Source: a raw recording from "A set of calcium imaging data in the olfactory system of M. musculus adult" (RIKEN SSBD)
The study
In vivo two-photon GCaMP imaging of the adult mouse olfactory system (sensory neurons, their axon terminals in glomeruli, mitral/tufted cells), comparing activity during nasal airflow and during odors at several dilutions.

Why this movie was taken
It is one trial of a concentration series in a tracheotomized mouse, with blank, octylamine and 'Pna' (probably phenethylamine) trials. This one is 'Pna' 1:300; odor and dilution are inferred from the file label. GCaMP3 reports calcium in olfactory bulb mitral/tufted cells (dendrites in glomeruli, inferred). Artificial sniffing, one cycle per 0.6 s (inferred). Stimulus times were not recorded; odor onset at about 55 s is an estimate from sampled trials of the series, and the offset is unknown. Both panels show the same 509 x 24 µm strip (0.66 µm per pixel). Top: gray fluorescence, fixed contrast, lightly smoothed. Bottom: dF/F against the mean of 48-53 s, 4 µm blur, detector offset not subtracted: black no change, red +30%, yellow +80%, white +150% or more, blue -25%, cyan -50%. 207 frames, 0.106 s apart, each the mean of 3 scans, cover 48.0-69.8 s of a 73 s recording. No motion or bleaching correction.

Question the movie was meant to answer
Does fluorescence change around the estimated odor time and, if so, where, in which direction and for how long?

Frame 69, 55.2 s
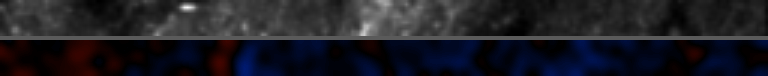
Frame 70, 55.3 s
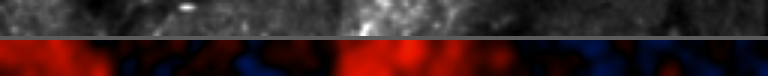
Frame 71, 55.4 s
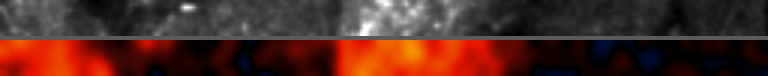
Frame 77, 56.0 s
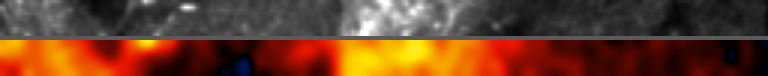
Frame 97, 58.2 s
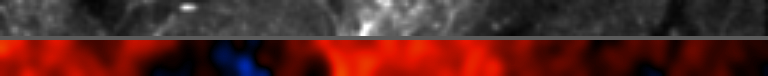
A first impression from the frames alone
A resting-active structure fails to rise on the very first odor sniff, stays low for the whole response and recovers within about 0.2 s. The frames show this structure still below baseline at 55.3 s while both main groups jump up. It is faint in raw fluorescence from 56 to 61.7 s and visible again at 61.9 s. Before the odor it pulsed with the sniffs. The opposing signal therefore acts on the first odor-bearing sniff and lets go as fast as the excitation ends, with no slow build-up. That timing fits fast feedforward or lateral inhibition, or loss of its own airflow drive, better than slow adaptation or a blood-volume change. The notes say other trials of this odor repeat it and the blank does not. Which circuit does this is inference. A submicron focus change tied to the odor period is the main competing reading, because the object is small and bright.

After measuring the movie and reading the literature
Odor suppresses a resting-active spot within one sniff
In three of three trials of one smell in one mouse, a small bright spot in the olfactory bulb that normally flickers with every sniff of clean air loses most of its flicker from the first scented sniff, fades over about a second, and returns within one or two sniffs after the smell ends.

First, what could not be tested: there is no calcium-insensitive marker, depth series, spike recording or sensory-terminal imaging, so cause and site are inferred. The data are one spot in one mouse.

Olfactory bulb output cells are often active at rest because airflow drives them at each sniff. A spot about 4 by 6 µm in this strip pulses at the 1.67 Hz sniff rate in clean air. When Pna arrives at about 55.3 s the middle and end of the strip jump up, and the spot's pulse is largely missing. In 3 of 3 Pna trials the first odor sniff raises it by 2.7, 4.4 and -1.5, against 15-19 on average for preceding sniffs and +23 in the blank. None of 55 pre-odor sniffs across five movies was as small. Across the odor, 27 of 30 sniffs are below the trial's smallest earlier pulse; three are not, so this is strong suppression rather than complete silencing.

The first reader's 'no slow build-up' is wrong. Brightness falls with a time constant near 0.7 s and reaches its floor by about the third sniff. Abrupt loss of drive followed by calcium decay would do this, and so would inhibition building over a few sniffs. Recovery is fast but stepped: a partial pulse at 61.4 s, a full one at 62.0 s.

Could processing have produced it? Each frame averages three scans (0.106 s), which limits timing to about one frame but cannot remove a 0.6 s pulse. The effect is in the gray panel, so the dF/F blur and baseline did not create it; display gamma was undone. Focus is the main concern. The fitted spot shifts up to 1.1 µm and broadens slightly during odor, which counts against me. But a bright body 38 µm away keeps its position, width and integral (+3, -5, -9%) while the spot loses 66, 49 and 48%. Depth movement of the spot alone is not excluded.

I withdraw the idea that the whole surrounding glomerulus loses its rhythm: with bright structures masked, the neuropil effect is small, inconsistent, and in one trial does not recover on one side.

The kind of event is known. PMC3578271 describes continuously active cells inhibited by odor, with slow calcium fall and fast return, and confirms reduced firing by recording. PMC6597857 reports suppression under artificial inhalation. What is left is a sniff-resolved example. Whether bulb inhibition or loss of receptor-neuron drive causes it remains open. Octylamine, in one trial, first excites the spot, so the effect differs between odors here. The likely source paper was not readable.

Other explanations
(1) Receptor-level loss of airflow/basal drive. For: the airflow modulation is what disappears; odor inhibition of receptor neurons is in print by title (Inagaki et al., cited in PMC7335155). Against: no presynaptic recording; surrounding neuropil loses only part of its modulation and inconsistently. About 0.3 conditional on real suppression.
(2) Odor-locked focus or lateral shift. For: strip registration reports 0.4-1.0 display px of y shift on the left side in Pna trials, and the spot fit moves 0.5-1.6 px (up to 1.1 µm) and broadens slightly. Both estimates are biased when a spot fades on a changing background. Against: the bright body's fitted position, width and integral barely change; simulated blur strong enough to give the net loss (about 5-6 px) would cut the body from 105 to about 70 and raise neighbouring modulation. An axial move of the spot's depth alone is not excluded, and no red marker exists. About 0.08.
(3) Neuropil subtraction artefact: raw spot falls 23-33%. Below 0.02.
(4) Blood-volume change: local, onset within one sniff, recovery in 0.2-0.6 s. About 0.02.
(5) Slow adaptation or bleaching: first-sniff rise already missing, fast recovery. About 0.01.

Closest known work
Nearest: PMC3578271 (opened). 'INHIBITED signals typically had a slow onset but often rapidly returned to the baseline'; 7 of 7 recorded cells were continuously active and reduced firing (median -88%); 12% of responding cells. Same: resting activity, slow fall, fast return. Left as new here: only that, under artificial sniffing with GCaMP3, the airflow pulse is missing on the first odor sniff in 3 of 3 trials of one odor at three labelled dilutions, in one spot.
PMC6597857 (opened): artificial inhalation, GCaMP6f; inhalation-linked suppression in 9% of MC-odor and 2% of tufted-odor responses, dependent on baseline activity.
PMC11908152 (opened): suppressed MTC glomeruli in awake mice, modelled by intra- and interglomerular inhibition.
PMC7335155 (opened): receptor antagonism in mixtures; inhibitory responses easier to see in glomeruli than OSN bodies.
PMC4219419 and PMC3610170 (opened): no direct match in the passages read.
PMC13116878 (abstract only, not opened): airflow-evoked basal glomerular activity.

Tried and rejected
WITHDRAWN: a glomerulus-wide loss of sniff modulation. My earlier 'spot-free' window (x 210-236) contained another resting-active blob. With bright structures masked, left neuropil changes 2.05±0.36 to 0.98±0.27, 2.06±0.20 to 1.52±0.23 and 2.01±0.40 to 1.72±0.20 (the last two within noise or nearly so); right neuropil falls 18-29% but does not recover in Pna300 (1.43±0.17). In the blank both rise. A partial effect on neuropil remains possible.
Phase correlation failed on a library argument. Strip cross-correlation shifts are biased by excitation, so fits to the bright body were used. Step-plus-exponential onset times (54.8-55.0 s) were pulled early by the sniff trough. Texture contrast as a focus test was inconclusive. A second dimming spot (x 264, y 34; 85, 59, 80) sits on the strip edge and was not counted; the blob at x 225 ramps up before the odor.

